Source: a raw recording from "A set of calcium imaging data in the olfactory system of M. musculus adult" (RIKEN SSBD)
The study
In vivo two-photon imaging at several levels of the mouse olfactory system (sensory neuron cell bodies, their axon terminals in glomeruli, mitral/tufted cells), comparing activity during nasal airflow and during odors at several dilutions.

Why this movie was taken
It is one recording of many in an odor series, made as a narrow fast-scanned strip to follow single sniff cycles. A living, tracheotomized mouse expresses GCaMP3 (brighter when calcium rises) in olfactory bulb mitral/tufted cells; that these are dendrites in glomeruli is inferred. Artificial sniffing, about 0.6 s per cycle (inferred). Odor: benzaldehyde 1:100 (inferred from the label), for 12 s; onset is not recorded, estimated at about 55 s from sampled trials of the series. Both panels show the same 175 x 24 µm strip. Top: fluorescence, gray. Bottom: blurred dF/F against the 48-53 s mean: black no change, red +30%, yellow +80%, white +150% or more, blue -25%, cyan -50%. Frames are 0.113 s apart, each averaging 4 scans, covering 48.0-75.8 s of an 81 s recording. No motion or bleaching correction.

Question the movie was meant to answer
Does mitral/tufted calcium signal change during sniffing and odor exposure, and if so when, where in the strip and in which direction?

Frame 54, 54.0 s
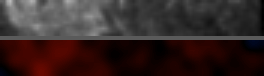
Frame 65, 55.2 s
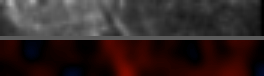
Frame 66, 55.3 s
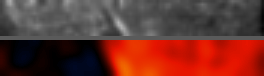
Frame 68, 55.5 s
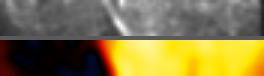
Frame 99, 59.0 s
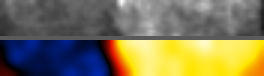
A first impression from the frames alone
The border process fires early, shuts off during the odor, may fall below its resting level, and is faintly visible again when odor ends. Seen: the process brightens at 55.2 s, one sample before the broad response. It is strong at 55.5-56.7 s, including the neighbour's trough at 55.9 s. It fades from about 57 s and is nearly invisible by 58.5-59 s. From 59 to 66 s its place looks like a dark gap, although it was visible at rest, and a faint process is back at 67.5-67.6 s as the neighbour clears. The blurred dF/F stays positive there, probably because of spill from the neighbour, so any undershoot would be hidden. Known: mitral/tufted cells can show excitation followed by inhibition. Inference: this may be one cell's dendrite with a brief onset burst and then sustained inhibition, unlike the tonic, sniff-pulsed dendrites beside it. That would mark odor onset rather than odor presence. Earlier notes report that the brief response recurs in three other recordings; the possible undershoot is new here.

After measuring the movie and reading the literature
Border process marks odor onset, then goes quiet
In four of four recordings of one field in one mouse, a thin process between two glomeruli lit up just before its neighbour when odor arrived and went quiet within about three seconds while the neighbour stayed active for 12 s; a large fall below its resting level was not found, though a small one cannot be excluded.

Not tested: no static label, z-stack, other dilution, other odor or blank was available, so cell identity, axial shift and mechanism stay open. All counts are trials of one process.

When odor arrives, the tissue right of the border brightens and pulses with each artificial sniff until the odor ends. A thin oblique process on the border behaves differently in 4 of 4 recordings. It rises from 55-63 to 222-236 gray units, falls to half by 57.1-57.45 s and to a tenth by 58.0-58.35 s, while the far neighbour is still at 62-67% of its peak late in the odor. Subtracting the scaled late response leaves this one line. It crosses threshold one frame earlier than the neighbour in 4 of 4, but at equal fraction of peak the lead is only 0.03-0.09 s, less than a sample.

The claimed fall below rest is not supported. Raw light stays above rest. Local contrast does fall by roughly half in all four, hence the dark gap. A process on the slope of a bright neighbour must lose contrast, and display smoothing adds to it. The neighbour's sniff pulses show how much: observed minus predicted contrast is +2.2, +4.6, +1.4 and -1.0, negative in 1 of 4, and nine variants of the test agree. Deleting half or all of the resting process from the data gives -6.1 and -14.0, so a large dip would have been seen.

Against this reading: using the slow decline of the neighbour instead of its sniffs, the drop exceeds prediction in 3 of 4, clearly in one. At places without the process the sniff prediction errs by up to 9 units. One recording leaves a significantly positive residual, so the spill model is imperfect. After odor the raw ridge is 7.5-12.3 units above rest. A dip of about a quarter of resting signal therefore remains possible. Lateral drift during the fade was under 1 pixel and cannot remove the process, but axial shift was not measured.

The best reading is a phasic onset response that returns to about rest and is then masked by its neighbour's glow. Whether adaptation, lost input or inhibition ends it is untested.

Nearest known, and opened: PMC4219419, where tufted cells in 15 s odors respond fast, adapt to a weaker tonic level and were proposed to signal odor onset. What is left as new is small: one process that returns nearly to rest beside neuropil that stays active. The source paper could not be found, so it may already plot this.

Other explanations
(1) Sustained fall below resting calcium (first reader): a loss of 50% or more is opposed by the sniff test (mean residual +1.8, injected 50% gives -6.1), probability 0.08. A dip of about 25% or less is not excluded; the slow-slope check leans that way in 3 of 4. Inhibition that leaves calcium at rest is untested. 
(2) Process leaves the focal plane: lateral drift by the end of the fade (frames 90-112) is 0.2-0.9 px (under 0.6 um), reaching 0.9-2.0 px later and persisting after odor when the process is visible again; tuft structure correlation falls only to 0.74-0.89 and partly because its activity changes. Axial shift was not measured directly. 0.05. 
(3) Burst is neighbour spill or saturation: burst minus scaled late response leaves one narrow oblique line in 4 of 4, brighter than both flanks. 0.01. 
(4) Early onset reflects greater brightness: part of the one-frame lead is; at equal fraction of peak it is 0.03-0.09 s, same order in 4 of 4. 
(5) Another cell type or several bundled processes: width is about 6 um after smoothing and clipping; not testable.

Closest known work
PMC4219419 (opened, passages; nearest): tufted cells during 15 s odors give a fast phasic response decaying to a weaker tonic state, over 70% peak within 3 s, proposed to transmit odor onset. Same: onset marking in a long odor, two-photon GCaMP. Differs: cell bodies; a tonic remainder is kept. Left as new: only that one process returns to near rest beside neuropil that stays active, n = 1 process. 
PMC8059884 (opened, passages): adapting and suppressive glutamate and calcium signals on mitral/tufted dendrites, adaptation more common at higher concentration; glomerular averages, 4 s odors. 
PMC3578271 (opened, passages): juxtaglomerular ON, OFF and INHIBITED cells close to glomerular borders; 2 s odors. 
PMC6597857 (opened, passages): artificial inhalation, diverse sister tufted cells, GCaMP suppression rare; single inhalations. 
PMC5890244 (opened, passages): sister cells diverse, early excitatory transient to the strongest ligand; spikes, first sniff. 
PMC4585128 (abstract only): habituation after 30 s odor attributed to reduced peripheral input.

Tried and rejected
Simple flank subtraction: small late drop 18.3 -> 14.7 in the main movie, 12.5-15.4 late in the others vs 16.4-21.0 at rest; a linear flank average is biased when the process sits on a step edge. Offset slope for prominence (-0.11 to -0.12) nearly equals the late-vs-rest slope, but a dip recovering with the neighbour would look the same. For raw ridge the offset slope (0.21-0.29) is below the late-vs-rest slope (0.34-0.45), i.e. light stays raised after odor. Slow-slope test: see details, leans to a small dip in 3 of 4, confounded. FOV1_24 residuals are significantly positive (raw CI 2.8 to 11.2), so the spill model is not exact. The process's own sniff power at rest is weak (0.15-0.25 of power vs 0.67-0.78 in the neighbour). 
Processing: the display is gamma-coded, lightly smoothed, clipped and averaged over 4 scans in one plane. Smoothing widens the spill and can create the gap look; clipping flattens the burst peak; averaging limits the onset lead. None can produce the burst or its shut-off, which form a separate line brighter than both flanks. Bleaching cannot explain a loss that is regained after odor. The excerpt starts at 48 s, so earlier baseline was not seen.

